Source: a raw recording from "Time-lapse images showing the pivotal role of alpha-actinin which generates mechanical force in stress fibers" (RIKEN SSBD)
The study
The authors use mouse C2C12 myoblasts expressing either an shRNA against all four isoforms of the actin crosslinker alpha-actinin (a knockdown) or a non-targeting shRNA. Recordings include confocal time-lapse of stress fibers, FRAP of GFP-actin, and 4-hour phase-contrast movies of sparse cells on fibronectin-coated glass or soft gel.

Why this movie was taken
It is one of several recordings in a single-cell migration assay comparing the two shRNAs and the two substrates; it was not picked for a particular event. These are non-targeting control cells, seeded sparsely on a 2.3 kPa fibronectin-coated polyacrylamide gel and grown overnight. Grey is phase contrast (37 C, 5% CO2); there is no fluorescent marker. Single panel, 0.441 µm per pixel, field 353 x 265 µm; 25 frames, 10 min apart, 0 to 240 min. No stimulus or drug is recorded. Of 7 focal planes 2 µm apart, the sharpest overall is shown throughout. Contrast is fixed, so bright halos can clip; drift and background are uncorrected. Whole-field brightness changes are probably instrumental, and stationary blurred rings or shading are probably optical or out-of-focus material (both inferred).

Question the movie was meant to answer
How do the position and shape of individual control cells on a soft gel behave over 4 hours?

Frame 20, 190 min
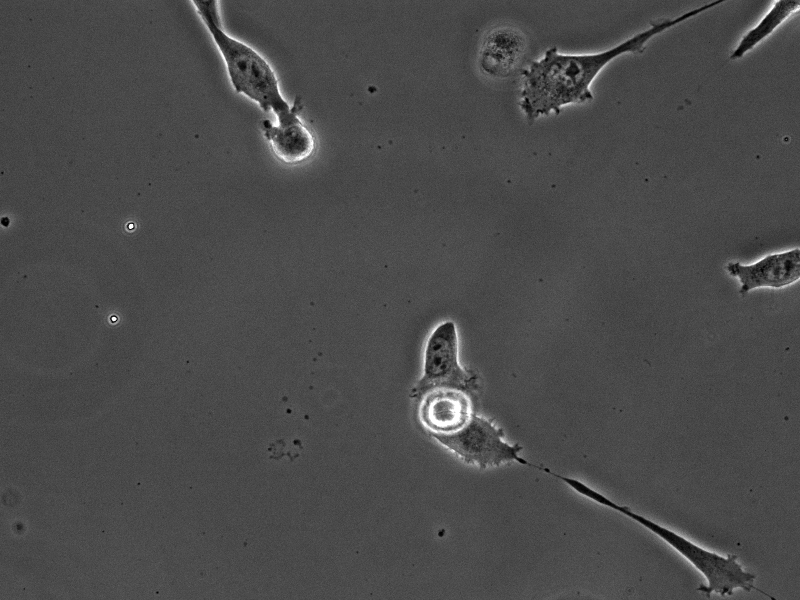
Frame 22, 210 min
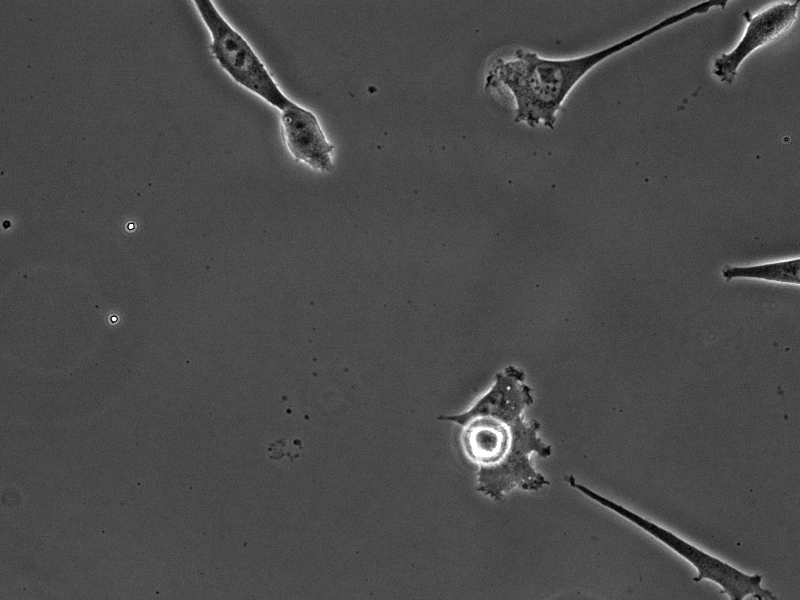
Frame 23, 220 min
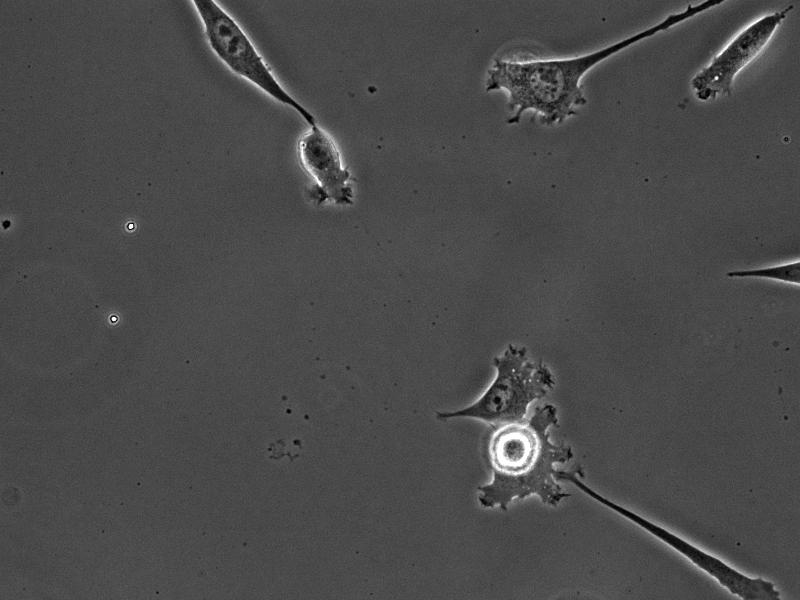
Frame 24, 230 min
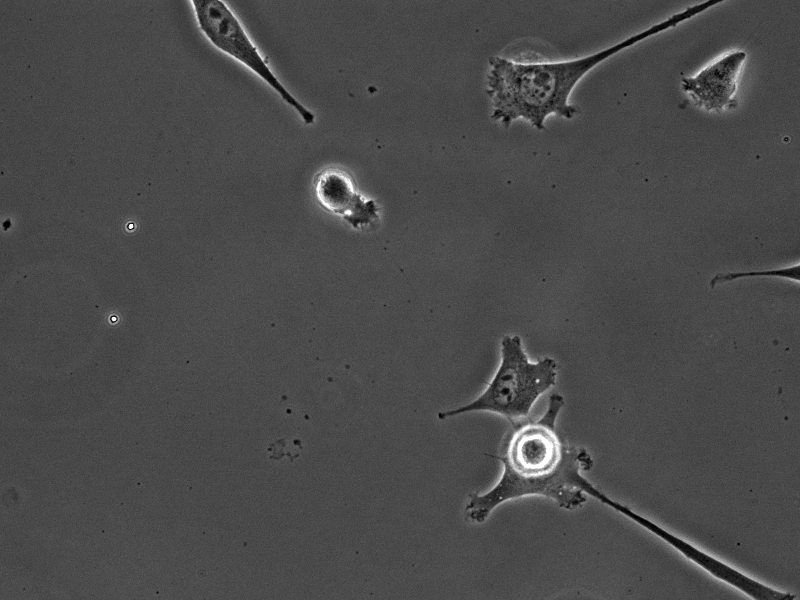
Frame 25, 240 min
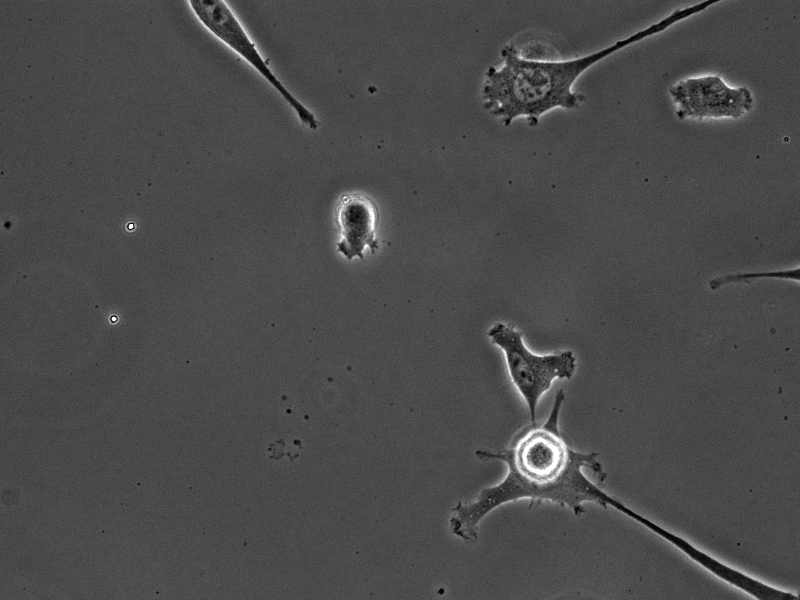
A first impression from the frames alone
Dividing cell seems to leave an adherent, ruffling, apparently anucleate process behind, then regains it. Seen: after cleavage (180 min) the link between one daughter and the old process became beaded (190) and then was no longer continuous (200-210). The process's near end stayed fixed instead of recoiling, and its far lobe kept ruffling. The daughter then pushed a lobe to exactly that end (220), and the outline looked smooth and continuous at 230-240. Inference: either reversible thinning with a sub-resolution tether, true severing and re-fusion of a cytoplasmic fragment, or simple overlap. The lack of recoil suggests the process was held by its own gel adhesions. Transient loss and recovery of cytoplasm after division on a soft substrate is not explained by the background.

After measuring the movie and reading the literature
Dividing cell's tail seems lost, then regained
In one of six divisions where a muscle precursor cell kept a long tail, the tail thinned to a beaded thread and had no visible link to the cell for 10 to 20 minutes, until a daughter cell grew back to its end; whether it was truly cut and re-fused is untested.

Two tests would settle this and neither can be run here: whether a membrane tube persisted at 200-210 min, and whether cytoplasm flowed again after 220 min. What follows is what one event shows.

A large control myoblast on a soft gel carries a long tail that leaves the field. When the cell rounds to divide (160-170 min) the tail stays thick and attached. The part nearest one daughter beads at 180 min and by 190 min is a one-pixel thread with two beads. At 200 min a thread still points to the daughter; its last stretch is lost in the halo and the tests disagree there. At 210 min about 6 um separates them with no detectable line (3.5 against a null 95th percentile of 3.9). The same test finds the 190 min thread (16.2) and a synthetic thread of peak 15, but misses one of peak 5. A simpler test had given weak positive values on two lines to the lobes. So the earlier tether was gone, while a thinner one could remain. The frames are single planes, not projections; a link lifted out of the plane could also look broken.

The thick part did not spring back (range about 4 um), though a faint thread about 10 um long vanished. Its near end formed a small ruffle and its far lobe kept changing shape, with no nucleus in view. The far tip is outside the picture, so "anucleate" is inferred. At 220 min a daughter lobe met the forked end; by 230-240 min they shared one smooth outline, which overlap could also give.

Of six divisions in three movies in which a cell kept a process, only this one shows loss and recovery; none of five other movies repeats it. In control 0204_5 a daughter flows back along its tail without a visible break, so the usual sequence may be retain, thin, reoccupy. One event says nothing about alpha-actinin or stiffness.

I favour a retained tail taken back by a daughter (88%), split between an unseen tether (40%), a break with overlap (30%) and a break with fusion (18%). 

The nearest paper opened is PMC7619237 on protrusions kept through division; respreading along retraction fibers and their severing is in PMC7614879; fusion of severed worm axons in PMC10167995. What remains new is the brief apparent separation and return. The likely source article, PMC9958379, was identified but not opened.

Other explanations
1. Broke, then touched or overlapped without fusion, 30%. For: at 220 min the forked tip lies on or beside the daughter's lobe with a bright line between. Against: the smooth conical base at 230-240 min.
2. Broke, then fused, 18%. For: ruffling end at 210 min, smooth union later; myoblasts can fuse when differentiating (established knowledge). Against: no marker, one event, proliferating cells, 0 repeats in 5 movies.
3. The process belongs to another cell outside the field, 6%. For: its far end is never seen. Against: it tapers from the large cell for 150 min and stays joined during rounding.
4. Optical or processing cause of the apparent gap in an otherwise unchanged thick link, 6%. Each frame is one of 7 planes, the same plane throughout, not a projection or average, so nothing was blended or spliced. A link lifted out of that plane, or lost under the daughter's halo, could make a false gap. Against: the 190-200 min thread and the debris are sharp in the same plane.

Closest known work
Nearest opened: PMC7619237 (passages read), "isomorphic" division, where elongated endothelial and other mesenchymal-like cells keep interphase shape through mitosis. Same: a long protrusion survives division. Differs: here the body rounds fully; no loss and recovery of a protrusion in the passages read.
PMC7614879 (passages read): daughters respread along retraction fibers to reoccupy the mother's footprint; Ras-V12 contractility severs the fibers; divisions on 2-12 kPa gels included. Same: adherent links guide respreading and can break. Differs: thin fibers, not a thick ruffling tail that is contacted again.
PMC10167995 (passages read): severed C. elegans axon pieces reconnect and fuse through EFF-1. Same: rejoining of a severed process. Differs: laser injury, neuron; it also notes that pieces can connect without fusing in EFF-1 mutants.
PMC5290330 (search abstract only, not opened): human radial glia keep the basal fibre at vertical division.
Searches for rejoining of anucleate fragments and self-contact fusion returned nothing relevant.
Left as new: only the 10-20 min of apparent separation and the return of a daughter to the tail's end, in one cell.

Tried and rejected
Drift, brightness change, duplicated frames: rejected.
A fixed-line ridge test across the gap gave line-dependent values, two of them nominally below 0.03; replaced by a fan search with rotated nulls and synthetic threads, which was not significant at 210 min. The switch was made after seeing the first result.
Area growth as proof of cytoplasm flow: rejected, because the process crosses the field edge and area falls again after contact.
Break and recovery in other movies: looked for by eye, none found. In control 0204_5 the link between two other daughters becomes a beaded thread, then is gone with the stump pulled back: this assay resolves such threads, and it shows what retraction after apparent breakage looks like.
Other focal planes: not available.

